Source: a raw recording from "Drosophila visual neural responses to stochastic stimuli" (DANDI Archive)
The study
The authors alter ion channel expression in single cell types of the fly's motion-detection circuit and ask how the timing of excitatory and inhibitory inputs relates to the speed tuning of motion detection. They image neurons in the optic lobe of living Drosophila by two-photon microscopy during visual stimulation.

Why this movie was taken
It is one of many recordings made to measure visual responses of individual cell types. This is a female control fly with no manipulation listed; other flies in the set carry RNAi against the calcium channel cacophony in CT1. The single panel shows lobula terminals of the inhibitory amacrine cell CT1 with GCaMP6f (brighter when calcium rises; 930 nm excitation). The clip is 195 frames, 0 to 59.69 s, about 0.31 s apart, each the average of 4 raw frames (4707-5486 of 11577), so faster changes are blurred. Times assume 13 Hz; the series header says 3 Hz, taken to be an error. Stored frames appear already motion-corrected; jumps and black margins can remain, and 13 strongly shifted raw frames were moved back. Smoothing 1 px, fixed contrast, enlarged 2x; possibly rotated or mirrored. Scale and stimulus times are not recorded. Horizontal stripes or uniform flicker are probably stray stimulus light. The clip was not chosen for its content and may be uneventful.

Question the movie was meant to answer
Does calcium in CT1 lobula terminals change during the visual stimulation session, and if so, where and with what time course?

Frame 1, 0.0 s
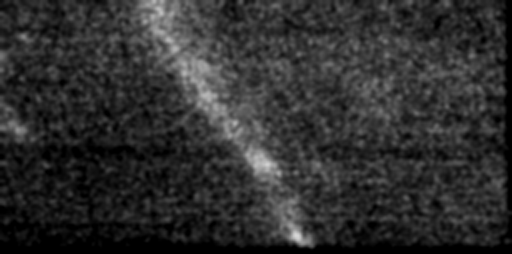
The inhibitory amacrine cell CT1 supplies the fly's motion circuit, and this band is probably its sheet of lobula terminals, in the first lobula layer, cut edge-on. From other work, a single GABAergic CT1 per optic lobe sends a terminal to nearly every column, in medulla layer 10 and lobula layer 1. Thin connecting neurites leave these terminals electrically isolated, so one cell can act as hundreds of local units. The lobula terminals receive OFF-pathway input, notably from Tm9, respond to local darkening and inhibit T5 dendrites, where the timing of inhibition against excitation helps set direction selectivity and speed tuning. The recording asks when and where calcium enters these terminals during visual stimulation; as a control, this fly should have normal cacophony channels.

GCaMP6f marks a continuous strip of terminals with brighter patches, one midway along its lower half and another at its lower end. These may be individual terminals or small clusters with more calcium, but uneven expression or focal depth would look the same. The weak patches at the far left edge could belong to another CT1 arbor, possibly in the medulla. A single noisy frame gives no baseline, so whether any column is responding remains open.

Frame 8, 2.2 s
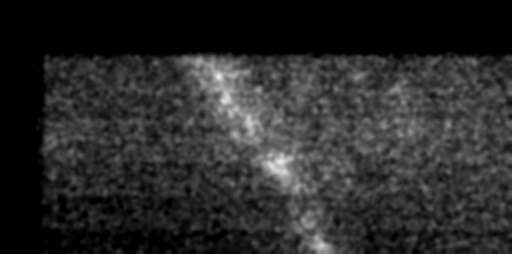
CT1's lobula terminals show no clear calcium response over these two seconds. The two brightest patches, midway down the lower half of the strip and at its lower end, keep roughly the same spacing and stay the brighter parts of that stretch in most frames. That makes them more likely to be fixed terminals or small clusters than noise, although GCaMP6f alone cannot separate steady high calcium from more indicator or better focus.

A terminal or cluster higher up the strip looks compact and bright at 1.2 to 1.5 s, then spreads into a diffuse glow at 1.8 s as the whole band softens. Because neighbouring terminals blur with it, tissue movement is more likely than a local calcium rise and fall. The brain then sits well off its usual place in the scan field at 2.2 s, probably because the fly moved; the far-left arbor is now out of view, so its absence does not mean its calcium fell.

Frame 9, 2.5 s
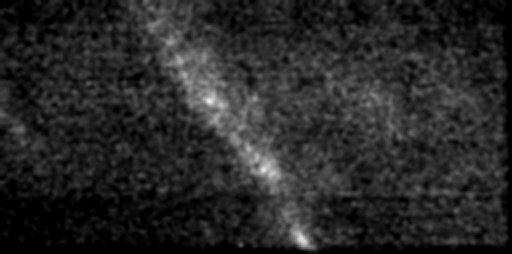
CT1's lobula terminals show no clear calcium response here. The brain has returned close to its usual place after the brief displacement, so the strip changes mainly because the same tissue is back in view. The two persistent patches, midway down the lower half and at the lower end, keep nearly the same spacing and stay bright, which supports fixed terminals or clusters whose calcium barely changed through the movement.

The far-left arbor is faintly visible again, confirming that its disappearance at 2.2 s was a loss of view rather than a fall in calcium. Higher up the strip, a terminal or cluster again looks compact and bright. It is probably the one that blurred at 1.8 s, and its return to a compact shape fits movement or refocusing better than a new calcium rise. The tissue around the strip also looks darker than at 2.2 s, so that broader dimming is not a CT1 signal.

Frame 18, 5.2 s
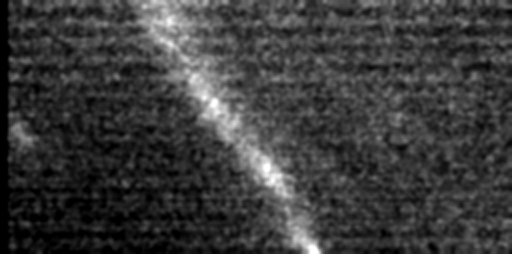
CT1's lobula terminals brighten together along the strip between about 3 and 4.6 s, the first sign of calcium rising in many columns at once. Above the neighbouring tissue, GCaMP6f in the upper strip, midway stretch, lower-half cluster and lower end is about 30 to 40% higher from 4.0 to 5.2 s than over the first three seconds. The opening seconds before the displacement were equally dim, so the low starting level is not an effect of that movement.

The strip gains total signal across its width without narrowing, so sharper focus alone does not explain the rise, and the far-left arbor shows no clear gain. Movement still adds fast changes: at 4.9 s several terminals and the far-left arbor sharpen together, and at 5.2 s they partly merge again. A modest shift in depth cannot be excluded.

Stripes crossing both CT1 and unlabelled tissue from about 3.4 s are probably stray stimulus light, so the display changed close to the start of the rise. A visual response across many columns is plausible, but one coincidence does not establish it.

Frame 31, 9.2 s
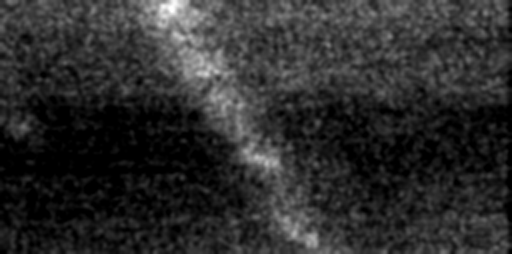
CT1's lobula terminals hold their raised calcium signal for about four seconds and then lose part of it. From 5.5 to 8.3 s GCaMP6f stays well above its opening level along most of the strip, although single samples differ: at 5.8 s a compact cluster midway along and the lower-half cluster stand out while the strip is displaced, and by 6.5 s the midway cluster has faded into the strip. Those quick changes are probably movement; the lasting elevation is better explained by calcium.

At 8.6 to 9.2 s the lower-half cluster falls by about a quarter and the lower end by more than a third, while the midway stretch falls less and the upper end stays bright. Calcium may therefore clear mainly from the lower columns. The cluster is also smeared at 9.2 s, so movement exaggerates the last part of the drop.

The fine stripes stop at about 8.6 s and give way to broad bands, so the fall coincides with a change in the display. The loss remains after the darker surrounding tissue is allowed for, so less stray light is not its main cause.

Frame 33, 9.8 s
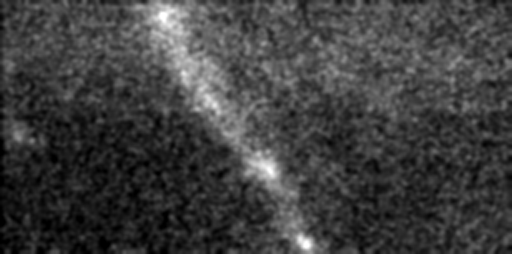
CT1's lower lobula terminals regain much of their GCaMP6f signal within about 0.3 s, and more of this is probably tissue settling back into focus than calcium entering. At 9.2 s the persistent lower-half cluster was smeared sideways. By 9.5 s it is compact and much brighter, and it stays so at 9.8 s, when the lower-end terminal is also a sharp spot. The whole strip narrows and straightens at the same time, as expected if the brain stopped moving, while the upper end stays bright and the far-left arbor changes little.

The unlabelled tissue beside the lower strip also brightens, so stray light adds some signal, but too evenly to explain the compact cluster. A real calcium rise there remains possible, since GCaMP6f can rise this fast and CT1 terminals can act separately. The recovery is incomplete: the lower-half cluster remains about a tenth below its level from 5.5 to 8.3 s, and the midway stretch is also lower. Movement therefore explains the dip at 9.2 s, while part of the fall that began at 8.6 s persists and may be calcium leaving.

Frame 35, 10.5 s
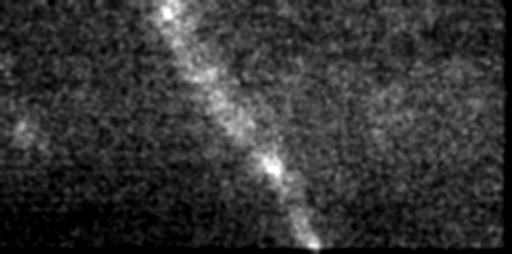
CT1's lower lobula terminals lose and regain their sharp GCaMP6f signal within about 0.6 s, again more likely through movement than through calcium leaving and re-entering. At 10.2 s the persistent lower-half cluster is drawn out along the strip, the lower-end terminal is dimmer and the far-left arbor is smeared toward the edge of view. By 10.5 s the cluster and the arbor are compact again, and new black margins confirm that the brain had shifted. One movement explains these changes in separate arbors better than synchronous calcium changes.

The cluster at 10.5 s looks at least as bright as at 9.8 s although much of the unlabelled tissue, especially above it, is darker, so extra stray light is an unlikely cause. A small local calcium rise is possible, but sharper focus would do the same. The lower-end terminal now lies at the image border, so its calcium cannot be compared fairly.

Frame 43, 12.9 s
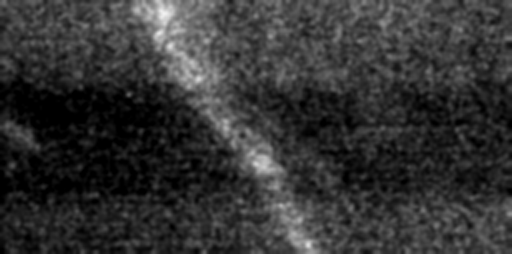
CT1's lobula terminals show no sustained calcium response here, although the persistent lower-half cluster may undergo a small local fall and partial recovery. Its GCaMP6f signal drops from a compact peak at 10.5 s to a weaker patch at 11.4 s, then is bright again at 12.0 to 12.6 s. Unlabelled tissue beside it is fairly dark at both 10.5 and 11.4 s, so stray light alone probably does not explain the drop. Focus might: the cluster is stretched along the strip at 10.8 s and flattened into a streak at 12.0 s, signs that the tissue was still moving.

The dimmer cluster at 12.9 s is weaker evidence for calcium leaving, because a dark band now crosses both CT1 and unlabelled tissue there. Background light changes between successive samples, so the display is probably changing quickly. Brief local responses to darkening could be blurred by frame averaging and the indicator's slow decay, so their absence here does not show that the terminals are silent.

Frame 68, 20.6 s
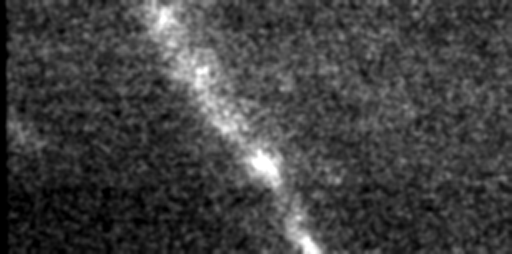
CT1's lobula terminals brighten together from about 19.4 s, the strongest candidate so far for calcium entering many columns. From 13 to 19 s the lower-half cluster holds a steady level. At 19.4 s it and the lower end brighten, the midway and upper-strip terminals follow by 19.7 s, and the cluster is brightest at 20.6 s. Above neighbouring tissue the gain from 19.7 to 20.6 s is more than a third in the lower-half cluster, about 30% midway, and 20 to 25% in the upper strip and at the lower end.

The strip keeps nearly the same width while its total signal grows, and the far-left arbor and nearby tissue show no matching gain. That favours calcium over refocusing or stray light, although a small depth change could contribute. Electrically isolated terminals can still rise together if they share visual input or a change in the fly's state.

The lower-end terminal had already brightened from about 15.4 to 17.5 s while the lower-half cluster stayed level, so columns do not always move together; the image border makes that comparison less secure.

Fine stripes are present from about 13.6 to 18.2 s and gone by 18.5 s, so the shared rise begins about a second after the display changed, but a link to the stimulus is a guess.

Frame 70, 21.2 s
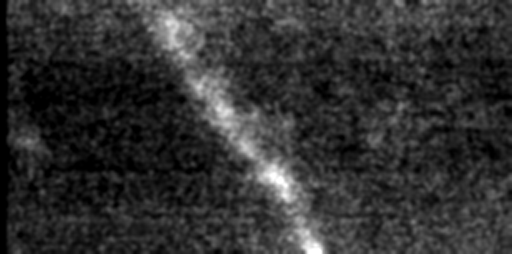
CT1's terminals keep most of their raised GCaMP6f signal through this 0.6 s, so the candidate calcium rise has not ended. The lower-half cluster falls by only about a tenth between 20.6 and 21.2 s and remains about 30% above its level before 19.4 s. The midway terminals barely change after neighbouring light is subtracted, and the lower end was still as bright at 20.9 s.

The cluster looks broad at 20.6 s and narrower afterwards, but it and the upper terminals shift downward by 21.2 s and the far-left arbor changes shape, so movement probably accounts for some of the small loss. GCaMP6f can decay this quickly as calcium is cleared, yet a brief local transient would have lost more of its signal; continued calcium in several columns fits better.

Unlabelled tissue around the midway strip darkens into a broad band, which explains why those terminals look dimmer. By 21.2 s the shift may also have brought a different part of the lower end to the image border, so that end cannot be compared fairly. The display has probably changed again, but no response can be tied to it.

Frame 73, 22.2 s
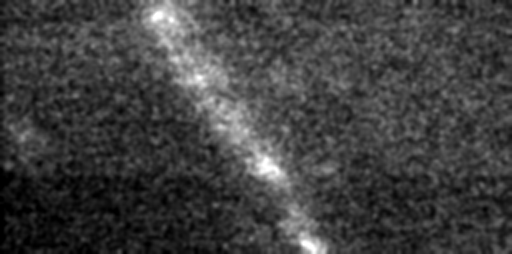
CT1's lower-half cluster dims further and then partly recovers within about a second, but it stays above its level before the 19.4 s rise, so calcium there has probably not returned to rest. Its GCaMP6f signal is drawn out along the strip at 21.5 s, compact but modest at 21.8 s, and brighter again at 22.2 s; on average it remains about 15% above the earlier level. The drawn-out shape points to movement for the quick dip. At 22.2 s the black margin beside the far-left arbor has gone and the cluster has shifted, so the brain has moved again and focus may differ.

Stray light also changes: a dark band covers the cluster at 21.8 s but lies mostly below it at 22.2 s. It cannot explain everything, because the lower-end terminal brightens while the surrounding tissue stays fairly dark.

Terminals at the upper end resolve into bright spots by 22.2 s, while those midway become broader and more diffuse. This uneven change could reflect local calcium or a tilt in focus, so no single column shows a secure new response on top of the shared elevation.

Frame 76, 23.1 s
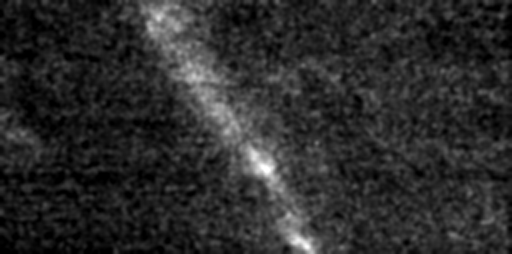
CT1's lower-half cluster keeps a raised GCaMP6f signal, roughly a fifth or more above its level before 19.4 s on average, while the upper strip has returned close to that earlier level. The cluster stays compact and bright at 22.5 and 22.8 s although the stray light over it changes, then weakens slightly at 23.1 s. The recovery at 22.2 s was therefore not a one-sample flicker, and calcium probably remains raised longer in these lower columns than in the upper ones.

The upper-end spot lasts through 22.5 s, then fades and spreads by 23.1 s, and the bright spot further down the upper strip dissolves into a diffuse band. The strip and far-left arbor keep shifting and the unlabelled tissue around the upper strip darkens, so defocus and less stray light explain part of this quick fading. They do not readily explain why the lower cluster stays high after neighbouring light is subtracted. Electrically isolated terminals could clear calcium at different rates. The lower-end terminal also remains bright but touches the image border, so its calcium cannot be compared reliably.

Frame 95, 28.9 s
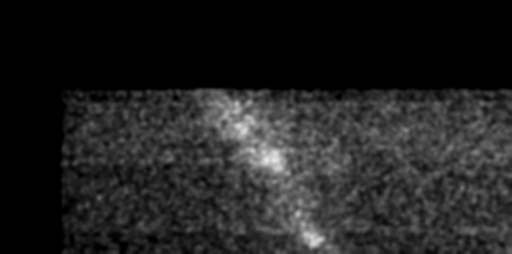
CT1's lower terminals lose part of their raised calcium signal in this interval, while the upper end shows no reliable gain. The lower-half cluster falls by about a tenth between 23.4 to 25.2 s and 25.5 to 28.0 s, and the lower end by about a fifth, whereas the midway and upper strip change little. That slow decline continues the fading of the rise that began at 19.4 s, and suggests that calcium clears later from the lower columns than from the upper ones. The lower end lies at the image border, so its fall is less secure.

The upper-end signal is diffuse at 24.0 s, broad at 24.9 s and more concentrated at 27.1 to 28.0 s, but its total varies from sample to sample without a clear step, so focus is enough to explain the sharpening. Likewise the lower-half cluster spreads at 24.0 s and is compact at 27.1 s without its total rising. Stray-light stripes cross the field from about 23.7 s and continue to 28.6 s with no matching rise in the terminals.

By 28.3 s the tissue is smeared, and by 28.9 s the brain has shifted strongly, probably because the fly moved. The upper end and far-left arbor are then outside the scanned area, so their calcium is unknown. The lower-half and lower-end clusters keep nearly the same spacing, but their softer signal probably reflects a depth change.

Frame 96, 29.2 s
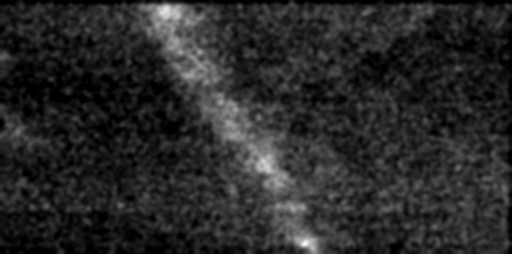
CT1's lobula terminals show no clear new calcium response here; the brain has returned close to its usual place within about 0.3 s, bringing the upper strip and far-left arbor back into view. The upper-end terminals reappear as a bright, compact patch, much as they were before the displacement, as expected of fixed terminals returning to view, although the patch touches the image border.

The lower-half and lower-end clusters keep nearly the same spacing. The lower-end terminal is a sharper spot, while the lower-half cluster is drawn out along the strip and well below its level at 25.5 to 28.0 s, and the terminals just above it are more diffuse. Calcium may have continued to fall in the cluster, but a tilt or incomplete return in depth would also lower its signal, so this single sample cannot separate them. Unlabelled tissue beside the upper and middle strip is darker, so less stray light adds to the dimming there.

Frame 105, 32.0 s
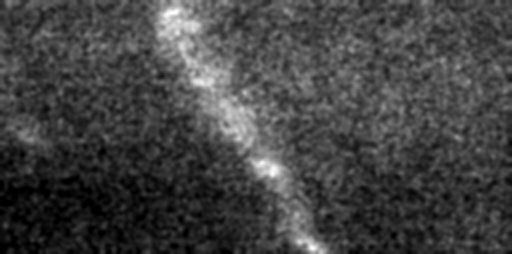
CT1's lobula terminals show no sustained calcium response here, but one terminal midway along the strip gives a brief candidate. Its GCaMP6f signal is a sharp spot at 29.5 s, merges into a diffuse band at 30.2 to 30.8 s, is bright in nearly the same place relative to the lower-half cluster at 31.4 s, and has spread out by 32.0 s. Two short calcium entries could do this, but the cluster and far-left arbor also sharpen at 29.5 and 31.4 s, so a fixed terminal moving in and out of focus is more likely.

The near loss of upper-end signal at 31.1 s is not calcium leaving: a straight edge cuts across CT1 and unlabelled tissue alike, probably because realigned raw frames lacked data there.

By 32.0 s the upper end is broad and bright and the lower-half cluster compact. Unlabelled tissue beside both has brightened since 31.7 s, so stray light adds to each. With that light subtracted, the lower-half cluster only returns to its level at 31.4 s, which refocusing explains without new calcium entry.

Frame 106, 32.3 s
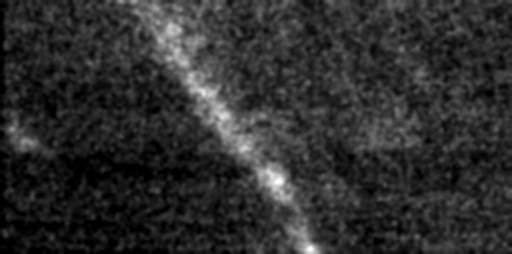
CT1's lobula terminals show no convincing calcium entry here; tissue settling back into focus explains most of the change. Within about 0.3 s the diffuse band midway along the strip narrows and resolves into a row of small spots, probably individual terminals or small clusters. The far-left arbor sharpens and brightens at the same moment, and the upper strip and lower-half cluster shift downward, so one movement affecting both arbors is simpler than calcium rising in many separate terminals at once.

The upper-end patch becomes dimmer and less broad, but unlabelled tissue around it darkens too, so less stray light accounts for at least part of that loss. This supports the earlier reading that stray light added to its brightness at 32.0 s.

The lower-half cluster stays bright as background light falls, so its signal is mostly GCaMP6f; whether calcium or indicator level sets it remains open. The lower-end terminal is again at the image border and cannot be compared.

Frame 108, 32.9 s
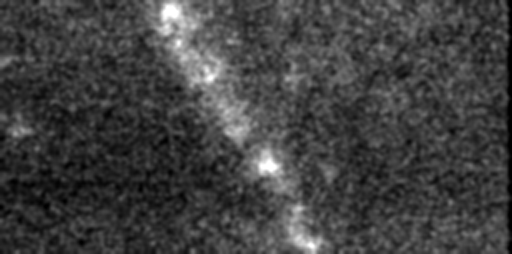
CT1's terminals change unevenly here, but the pattern fits movement better than calcium entry. At 32.6 s GCaMP6f signal softens along the whole strip and the far-left arbor almost disappears, a joint blur that fits tissue movement. By 32.9 s the lower-half cluster is more compact than at 32.3 s and its peak is a little brighter, yet its total signal above neighbouring tissue is the same, so it has sharpened without a measurable gain in calcium. An upper-end terminal becomes a sharp, bright spot and does gain signal; a brief local rise there remains possible. Both lie a similar distance above their earlier positions, so they are probably the same terminals carried by one shift.

Terminals just above the lower-half cluster stay more diffuse than at 32.3 s, and the far-left arbor only partly recovers. Semi-independent terminals could differ this way, but so would a tilted or altered focal plane. Unlabelled tissue brightens fairly evenly, so stray light adds signal without explaining the compact spots. More of the lower-end cluster is now in view, so its apparent gain is not a fair measure of calcium.

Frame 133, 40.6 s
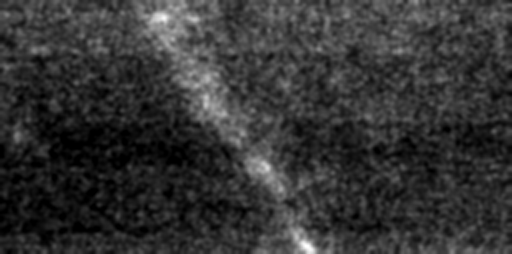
CT1's lobula terminals show no sustained calcium rise over these eight seconds, and the upper strip ends slightly dimmer than it began. GCaMP6f signal is diffuse at 34.2 s, but at 35.4 s the compact upper-end and lower-half clusters seen at 32.9 s return as the tissue comes back to almost the same position. The same tissue position gives the same pattern, which movement explains better than repeated calcium entry. From 36.9 s the far-left arbor is a single broader patch and the upper strip is diffuse, as expected at another depth.

Below these quick changes, the signal above neighbouring tissue drifts down, most in the upper strip, toward the low level of the opening seconds. Calcium may be settling to rest, though the change is small enough for slow drift in depth to contribute.

Stray-light stripes run from about 33.8 to 38.8 s and are gone by 39.1 s, much as they stopped just before the shared rise at 19.4 s. This time no region brightens after they stop, and the lower-half cluster weakens by 40.6 s with a dark band over nearby tissue. That weakens any link between the 19.4 s rise and the end of the stripes, although the stimuli may differ. The lower-end terminal stays bright at the image border.

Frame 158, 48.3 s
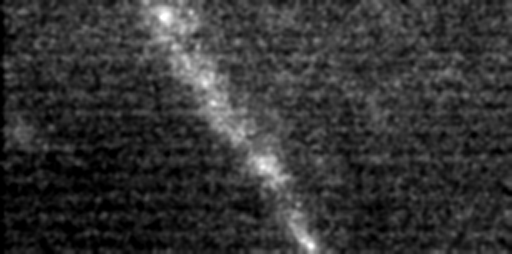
CT1's lobula terminals brighten together again from about 42.2 s and stay raised to the end of this interval, another candidate for calcium entering many columns. Between 42.7 and 44.1 s GCaMP6f above neighbouring tissue is 25 to 38% higher than from 38.0 to 41.9 s in the upper end, upper strip, midway stretch, lower-half cluster and lower end. The far-left arbor and nearby tissue show no matching rise, and the strip's width barely changes, so calcium fits better than a common sharpening. The surroundings of the upper strip are darker at 43.1 s, so stray light cannot explain it either; a modest depth change cannot be fully excluded.

Movement is superimposed. New black margins appear at 43.1 s, and the clusters spread into a smoother strip at 44.3 to 45.8 s and become compact again at 47.1 s. Through these changes of shape the total signal stays up and eases only slowly, so the smoother strip is not a loss of calcium.

Stray-light stripes return at about 43.8 s, roughly ten seconds after the previous bout and in line with bouts starting near 3, 14, 24 and 34 s, so the display probably cycles. The terminals do not follow it consistently: the first rise began with stripes, the second about a second after they ended, and this one about 1.5 s before they appeared.

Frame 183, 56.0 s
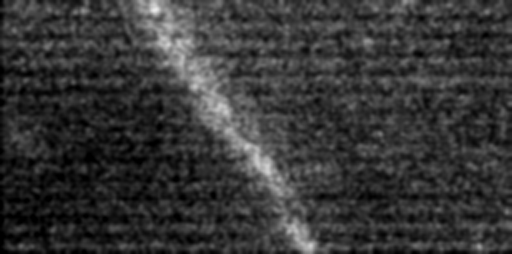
CT1's lobula terminals lose the raised signal of the previous seconds and then partly recover in the middle and upper strip. From 51.7 to 54.1 s GCaMP6f above neighbouring tissue is about 13 to 29% below its level at 45 to 49 s in every part of the strip, and the lower-half cluster is back near its opening level. The far-left arbor does not dim with it, so calcium clearing from many columns is a better reading than movement alone. The lower-half cluster is still compact at 50.8 s and weaker at 52.3 to 53.5 s, when broad dark bands cross nearby tissue. At 53.5 s it stands out from almost black surroundings, so the remaining signal is mainly GCaMP6f, whether from resting calcium or indicator amount.

From 54.5 to 56.0 s the upper strip and midway terminals are about 15 to 20% brighter, and the lower-half cluster rises less securely. Calcium may have re-entered them, but the strip also changes shape, becoming narrower and smoother by 56.0 s as the far-left arbor blurs, so the gain remains tentative.

Stray-light stripes stop near 49.2 s, about when the raised signal falls, and return near 54.2 s as the upper and midway signal recovers. Both changes resemble the first bout at 3 to 8.6 s, but the bouts between them did not show the same course, so a response to the display remains unproven.

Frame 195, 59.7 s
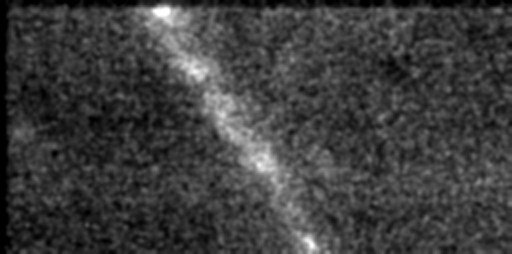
CT1's upper strip brightens near the end of the clip, a candidate calcium rise confined to part of the terminal sheet. Above neighbouring tissue, GCaMP6f in the upper strip and upper end is about 20% higher at 58.5 to 59.7 s than at 54.4 to 57.3 s, while the lower-half cluster and lower end show no reliable gain. At 58.5 s several clusters and the far-left arbor tighten together, and the strip softens at 59.1 s, so movement shapes the single samples. The upper-strip signal nevertheless stays high through the softening, which sharpening alone would not produce.

At 59.7 s the upper-end spot is very bright, but new black margins show that the brain has shifted and the terminal touches one, so the spot alone is weak evidence. The stray-light stripes stop near 59.4 s, keeping to the roughly ten-second cycle; the upper-strip rise began before they ended.

Across the minute, the clearest candidates are the shared rises that began near 3, 19.4 and 42.2 s, each lasting several seconds in at least the lower-half cluster. They do not follow the stripes in a fixed way. Brief or small local responses could still be hidden by movement and averaging.

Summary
CT1 is a GABAergic amacrine cell. From other work, its column-sized terminals are electrically isolated and, in lobula layer 1, receive OFF-pathway input, mainly from Tm9, and inhibit T5 dendrites (PMC6338461, PMC8371135), helping to shape direction and speed tuning. GCaMP6f shows what is probably a sheet of these terminals cut edge-on, as a continuous strip with brighter clusters midway down its lower half and at both ends.

The lower-half and lower-end clusters keep similar spacing throughout, so they are probably fixed structures. Movement makes the strip and far-left arbor sharpen and soften from sample to sample, and the brain shifts strongly at 2.2 and 28.9 s, returning within about 0.3 s. Beneath these quick changes, most of the strip brightens together three times: from about 3 to 8.6 s, from 19.4 s and from 42.2 to about 49 s. The far-left arbor and neighbouring tissue do not show a matching rise.

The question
Calcium in the CT1 terminals probably does change. Above neighbouring tissue, GCaMP6f along most of the strip rises by roughly 20 to 50% within one to two seconds in each of the three episodes. The first and third stay raised for about five to seven seconds. After the second, the upper strip is back near its earlier level by about 23 s, while the lower-half cluster stays raised to about 28 s. At 58.5 to 59.7 s only the upper strip and upper end gain signal. The strip gains total signal with little change in width, so sharper focus is an unlikely full explanation, though a depth change cannot be excluded without a reference marker.

The cause is open. Stray-light stripes suggest a display cycle of about ten seconds, in bouts of about five seconds. The first rise starts with stripes, the second about a second after they end, and the third about 1.5 s before they begin; other bouts bring no rise. Without stimulus times, visual responses and changes in the fly's state cannot be separated. Movement and averaging could also hide small or brief local responses.

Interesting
1. CT1's signal is uneven between terminals, with a lasting bright lower-half cluster and a weaker stretch below it. Columns may differ in resting calcium, terminal size or indicator content. I am fairly sure the pattern persists, but not why. A co-expressed calcium-insensitive red marker and a depth stack would separate these causes.

2. Many terminals brighten together although they are thought to be electrically isolated, and the lower columns stay raised longer after 19.4 s. Shared visual input or neuromodulation could raise calcium in parallel, with local differences in input or clearance. I am fairly confident of the shared signal changes, less so of their cause. Imaging with the red marker in darkness, then during wide-field and single-column OFF stimuli, would test it; CT1 cacophony RNAi would show whether that channel is needed.

3. The brain twice moves abruptly and returns. The fly may be struggling or contracting muscles, and behavioural state could alter CT1 activity. The first shared rise begins about a second after one such movement, but none follows the other. Movement is fairly certain; its cause and any neural effect are guesses. Filming the body during volumetric, motion-corrected imaging would test both.

